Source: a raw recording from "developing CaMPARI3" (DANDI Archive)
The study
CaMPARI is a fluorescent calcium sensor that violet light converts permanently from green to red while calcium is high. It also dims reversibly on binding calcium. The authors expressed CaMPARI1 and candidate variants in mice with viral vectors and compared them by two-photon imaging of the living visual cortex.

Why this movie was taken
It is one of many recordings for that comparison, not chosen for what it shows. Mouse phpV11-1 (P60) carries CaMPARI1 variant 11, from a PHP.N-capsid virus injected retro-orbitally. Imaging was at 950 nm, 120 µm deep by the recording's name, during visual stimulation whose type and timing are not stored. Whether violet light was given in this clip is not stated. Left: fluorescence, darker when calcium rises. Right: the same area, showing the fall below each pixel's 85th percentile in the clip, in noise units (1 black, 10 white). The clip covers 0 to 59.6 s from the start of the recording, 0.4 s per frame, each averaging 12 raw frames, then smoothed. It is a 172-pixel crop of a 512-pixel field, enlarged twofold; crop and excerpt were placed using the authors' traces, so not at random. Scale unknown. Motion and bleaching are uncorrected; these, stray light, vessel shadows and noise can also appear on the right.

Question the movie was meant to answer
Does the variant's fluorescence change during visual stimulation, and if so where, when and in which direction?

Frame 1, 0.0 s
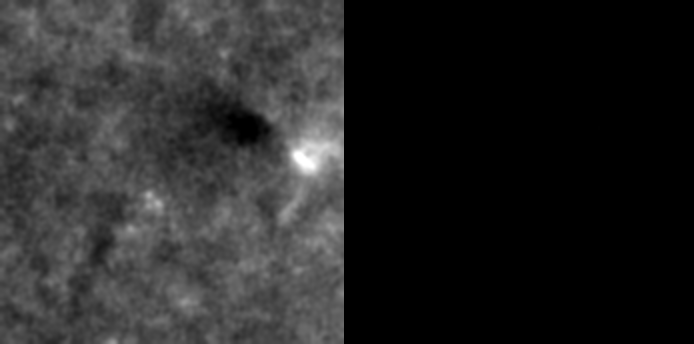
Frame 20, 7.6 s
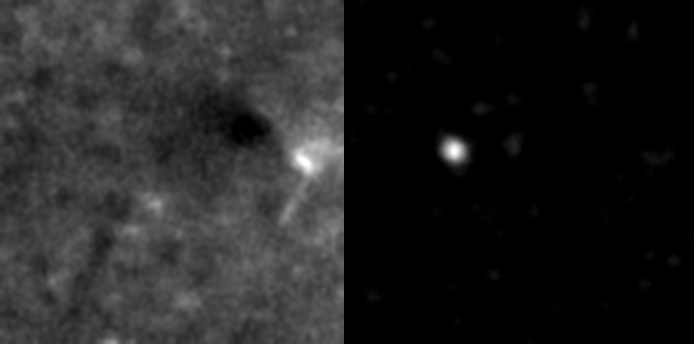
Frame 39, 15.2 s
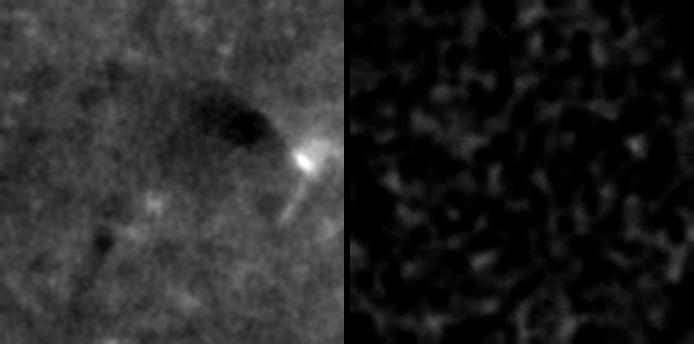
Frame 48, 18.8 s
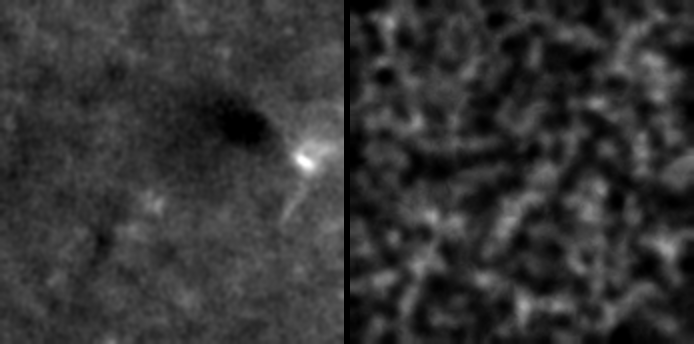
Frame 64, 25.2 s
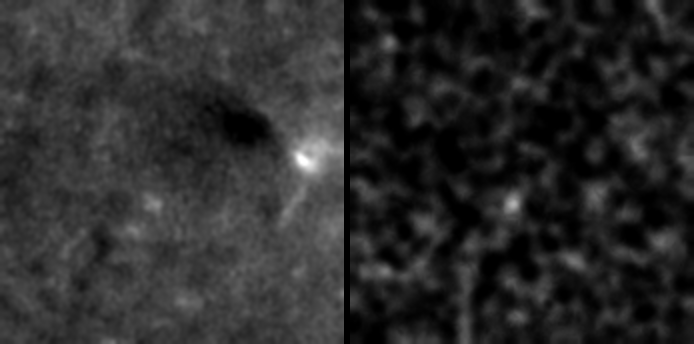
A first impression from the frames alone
One cell-sized patch dims about 13% and fully recovers. Seen: local dimming starts at 4.4-4.8 s, holds near 13% below its neighbours from 6.0 to 7.2 s, is half gone by 8.4 s and gone by about 12.4 s. It is roughly three times larger than any other local dip. Known: CaMPARI dims reversibly on binding calcium. Inferred: one neuron fired a sustained train and variant 11 reported it. It stands alone in a minute, which could mean sparse tuning or spontaneous firing.

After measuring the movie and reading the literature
One cell-sized spot dims once, then recovers
One spot of mouse visual cortex, roughly the size of a small cell body, dimmed by about 13% for three seconds and then recovered, as this calcium sensor is known to do when a cell becomes active; whether a visual stimulus caused it could not be tested.

What cannot be tested comes first: there is no stimulus log, no calcium-insensitive marker, no electrode and no access to the rest of the recording. Calcium, spiking and a link to the stimulus are inferences.

The dimming itself is real: one event, in one patch, in one movie. It starts at about 4.4 s, stays about 13-14% below its surroundings from 6.0 to 7.2 s, is half recovered by about 8.5 s and nearly gone by 12.4 s. None of 451 control positions fell more than 3.2%, against 11.8% here. The image moved by a tenth of a pixel at most, and registration changed nothing. Frame averaging and smoothing could not have made it: they stretch a 0.4 s transient to only 1.0 s, and no patch pixel was clipped. Excerpting did not create it but did select it: this is about the clearest dip in the recording, so its size is not typical.

CaMPARI dims reversibly on binding calcium, so a calcium rise in one cell is the natural reading. The patch is scarcely brighter than neuropil and has no visible outline, so a dendrite or glial process remains possible.

Was it evoked? The evidence is mixed. The recording lasts 321 s, forty 8 s cycles, which matches a related protocol of eight directions, five repeats, 4 s grating and 4 s grey. In five of six movies, crop brightness is lowest at 6-7 s of the cycle even with active spots masked (p = 0.0007 for those five). The sixth is reversed, which I attribute after the fact to stray light; counting it as it stands gives p = 0.08. Of 30 cell-dip onsets, 23 fall in the inferred stimulus half-cycle (p = 0.048), but 8 of 12 (p = 0.25) without this movie and the most active one; and in two of five movies the strongest dip starts outside it. Folding whole traces found no alignment (p = 0.21). In this patch one of seven inferred trials has a strong response; the other six average none. A sharply tuned cell would answer only once here, since eight directions need 64 s, but one answer does not show tuning. I put evoked at 60%.

A weaker dip at 44-46 s is suggestive only. Cell-sized dips occur in four of five other movies, all chosen for dips.

The nearest paper I opened, PMC9871923, already reports CaMPARI1 neurons in mouse V1 dimming during gratings by a median 10.5%. What is left is one example with variant 11. The deciding check is whether this patch dims again in the remaining 261 s at matching presentations.

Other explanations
1. Spontaneous burst (or one unrelated to the stimulus): about 30%. For: a single event; no mean response in trials 2-7; 2 of 5 strongest dips fall outside the inferred window. Against: starts about 0.5 s after inferred first onset.
2. Onset, novelty or arousal effect of the first stimulus rather than direction tuning: perhaps a third of the evoked reading. A tuned cell would respond once in this clip because 8 directions take 64 s, so this clip cannot separate them. The excerpt was placed on the recording's clearest dip, which makes a first-trial peculiarity somewhat more plausible.
3. Dendrite, glial process or astrocyte instead of neuronal soma: about 20% (within the calcium reading). For: patch barely brighter than its surroundings (477 against 464), no cell outline, half-depth area equivalent to 14 px, or 5.5-8 um only if the field is 200-300 um (assumed). Against: compact, filled, parts roughly synchronous.
4. Motion or focus shift: under 3%. 5. Vessel or passing-cell shadow: about 3%; no vessel, no travel. 6. Noise, bleaching, averaging or display: under 1%. 7. Stray light: cannot darken one compact patch.

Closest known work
Nearest: PMC9871923 (opened). CaMPARI1 in mouse V1 at 950 nm, 512 x 512, 30 Hz, 8 directions of 4 s then 4 or 8 s grey, 5 repeats; neurons dim during gratings, median -0.105 +/- 0.035. Same sign, similar size and method; differs in unmodified CaMPARI1, local injection, light anaesthesia (unknown here).
PMC6202339 (opened): CaMPARI2 functional imaging of grating responses in V1 at 950 nm; purified CaMPARI1 koff 0.29 per s (about 3.4 s). One-event decay here about 1.5-2.3 s, but variant, temperature and method differ.
PMC10570384 (opened): CaMPARI2 and gratings; mentions dynamic recording; no direct match.
PMC10213453, PMC9899252 (abstracts only): calcium imaging after systemic AAV.
Left as new: only that variant 11 after systemic delivery shows one such event.

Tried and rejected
Folding selected cells' traces at 8 s: p = 0.21, against. Event-onset concentration at 8 s (R 0.46, n 30) and 23 of 30 onsets in one half-cycle: lean on rec_15979564 (16 of 30 events, several simultaneous) and weaken without it. Two later dips, first seen in post hoc windows: after search correction one survives, one is marginal. A masked crop-mean test was added on review: result unchanged. Kinetic fits are limited by 0.4 s frames and smoothing. In the main movie's crop mean 16 s is slightly stronger than 8 s (0.56 against 0.52%), and 7 s is strongest in rec_15978742.

